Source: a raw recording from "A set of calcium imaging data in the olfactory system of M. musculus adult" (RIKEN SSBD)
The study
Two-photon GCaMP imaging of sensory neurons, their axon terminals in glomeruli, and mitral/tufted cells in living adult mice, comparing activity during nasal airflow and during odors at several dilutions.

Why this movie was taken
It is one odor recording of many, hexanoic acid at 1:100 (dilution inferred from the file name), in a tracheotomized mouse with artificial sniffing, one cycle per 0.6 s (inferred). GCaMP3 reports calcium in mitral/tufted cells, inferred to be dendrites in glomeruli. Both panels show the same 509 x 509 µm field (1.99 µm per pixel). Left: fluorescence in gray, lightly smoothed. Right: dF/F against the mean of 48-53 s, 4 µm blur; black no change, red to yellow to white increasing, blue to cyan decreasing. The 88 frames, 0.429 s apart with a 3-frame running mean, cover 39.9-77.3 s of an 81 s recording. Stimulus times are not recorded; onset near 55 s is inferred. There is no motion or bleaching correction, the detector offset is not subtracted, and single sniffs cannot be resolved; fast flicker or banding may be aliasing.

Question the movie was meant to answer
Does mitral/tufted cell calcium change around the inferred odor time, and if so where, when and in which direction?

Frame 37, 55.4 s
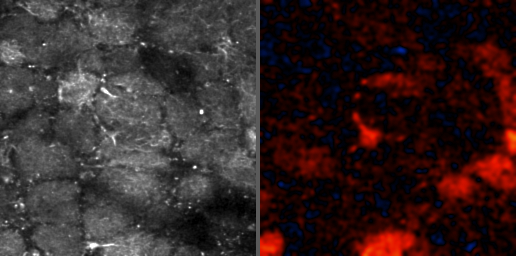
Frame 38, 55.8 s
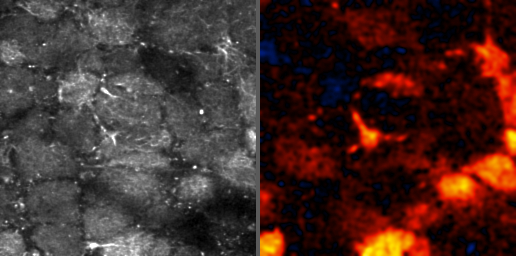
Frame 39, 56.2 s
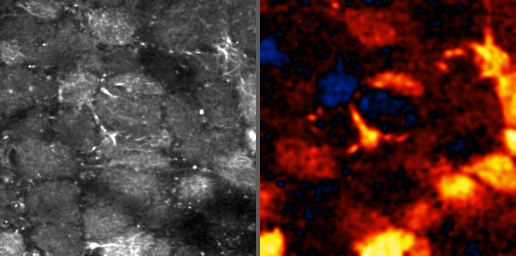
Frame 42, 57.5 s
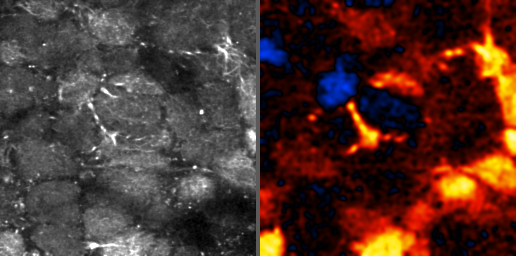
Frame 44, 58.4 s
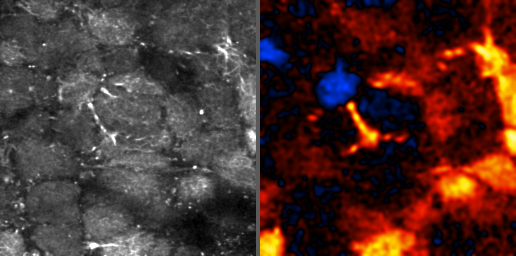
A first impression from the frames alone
Tip and main arm of an apparently single process end with opposite calcium changes. Seen: both parts rise during the response. At 68.3-69.6 s a compact spot at the tip remains or rises while the main arm falls below reference and stays there, weakening by 77.3 s. Inference: if this is one cell, its calcium is compartmentalised, with separate input or local conductances at the tip. If not, the tip belongs to another neurite or soma in contact with it. The tip's second peak coincides with the rapid recovery of the adjacent suppressed glomerulus, so it may receive input from that glomerulus.

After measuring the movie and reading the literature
Spot touching a nerve process brightens after odor
In one mouse's smell center, in three of three trials, a tiny spot at the end of a branched nerve process brightens late when an odor arrives and again when it stops, while the process itself dims, probably because the spot is a different cell that touches it, although this could not be proved.

What decides between one cell and two, a z-stack or a single-cell label, is not in this dataset; the assignment below is inference from one spot and one process in one field.

What is seen: hexanoic acid brightens a branched process beside the central glomerulus. When the response ends near 67.5 s the process falls below its pre-odor level, but a spot at its upper end, at the border of the brightest glomerulus, brightens again. In the main movie the spot goes from 0.20 to 0.69 dF/F between 67.4 and 69.1 s while the lower arm goes from 0.37 to -0.31. This happens in 3 of 3 trials. It is present before the dF/F blur, survives local background subtraction, and drift is sub-pixel. The 3-frame averaging affects both parts alike. No other-odor or blank control was available.

Two touching cells is the likelier reading, about 70%. In 3 of 3 trials the spot also starts 0.6 to 1.1 s late, and this holds in pixels that never saturate. Faster adaptation is clear in 2 of 3 trials; in the third, saturation obscures it. Factorisation with two to six components always separates the spot from the process, and the OFF rise ends 8 to 12 µm from it along the arm. Arm, branch and glomerulus together explain only 65 to 77% of the spot, while the branch trace alone explains 96 to 99% of the other arms.

Several measurements go against this. The spot is aligned with the arm and looks joined to it at the peak. Onset is 0.2 to 0.4 s later on the upper arm than at the branch point in 3 of 3 trials. A weak spot-like component extends along the arm beyond the spot's width, mainly in two trials; a distant side arm shows a similar component, so it is not specific. A second cell was not traced to any parent structure. One cell with a compartmentalised tip therefore keeps a real chance.

Input from the suppressed glomerulus is untested and weakly supported: the spot is excited while that glomerulus is suppressed, and the two correlate negatively around offset in 3 of 3 trials. Glomerular recovery is nearly constant while the spot's burst varies. The arm's dip may reflect silencing of tonic activity (inference).

Offset responses in a minority of bulb neurons are known: occasional in mitral cells (PMC4219419) and in 3% of responding juxtaglomerular neurons (PMC3578271). Neighbouring neurites with different response shapes are an ordinary example; only the single-cell reading would be new. The source paper was not found.

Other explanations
1) One cell with a compartmentalised tip, about 25%. For: alignment, apparent continuity, later onset nearer the tip, a weak tip-like component along the arm. Against: it needs a nearly independent compartment in both onset and offset; no OFF rise is seen beyond 4-6 px along the arm, though the arm's own fall could mask a weak one.

2) Input from the adjacent suppressed glomerulus, about 15% as a mechanism (compatible with either assignment; untested). For: contact, similar timing. Against: the tip is excited while that glomerulus is suppressed; correlation over f64-80 is negative, 3 of 3 (-0.40, -0.42, -0.26); the glomerulus half-recovers at 68.2-68.6 s in every trial while tip OFF amplitude varies 0.69-1.26 and its half-fall 70.6-72.2 s. Everything odor-locked turns near then, so coincidence is weak evidence.

3) Glomerular leak, blur, motion, focus or averaging, under 3%. Against: before the dF/F blur, flat surrounding ring, sub-pixel drift. The 3-frame mean smears both parts equally and cannot give one a late onset and a second peak. Projection in depth remains possible, but that is the two-cell reading.

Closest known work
Nearest: PMC4219419 (opened, passages read), in vivo two-photon imaging of mitral, tufted and glomerular-layer cells: mitral cells 'occasionally showed off-responses', rarely observed in glomerular interneurons, none in almost 1000 eTC-odor pairs. Same: OFF responses in a minority of output neurons. Differs: separate somata, no spot/process pair. Left as new: only this example, a small element with ON and OFF phases at the end of a process that is silenced.

PMC3578271 (opened, passages), juxtaglomerular neurons: 85% of responders ON, 12% inhibited, 3% OFF; OFF locks to odor offset. Differs: dye-loaded mixed neurons; in the passages read the OFF example is described only as rising at offset.

PMC5890244 (opened, passages), sister M/T cells: diverse timing and sign. Differs: spikes, first sniff only.

PMC6397951 (opened, passages): JG onset latency set mainly by glomerulus, spread about 150 ms. Differs: much shorter lags.

PMC6397952 (search opening only, not opened): M/T cells responding to concentration decrements.

Searches for compartmentalised calcium within one M/T process in vivo returned no match; that is not proof of absence.

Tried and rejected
- Display blur or neuropil as source: rejected by gray-panel ROI and ring subtraction.
- Motion or focus: drift 0.25 px or less.
- Saturation as cause of the late onset: rejected with never-saturated pixels.
- NMF component number: spot isolated with 2-6 components.
- Upper-arm lag as pure delay: a delayed branch trace (best lag 0.1-0.2 s) fits only slightly better than an undelayed one and worse than branch + tip; overlap and one-cell readings both remain.
- Field-wide OFF search: two patches pass, the recovering bright glomerulus and this spot; only the spot is above reference, so no parent structure for a second cell was found. This counts neither way.
- Pre-odor tip-arm correlation +0.47, -0.49, +0.28: inconsistent, no conclusion.

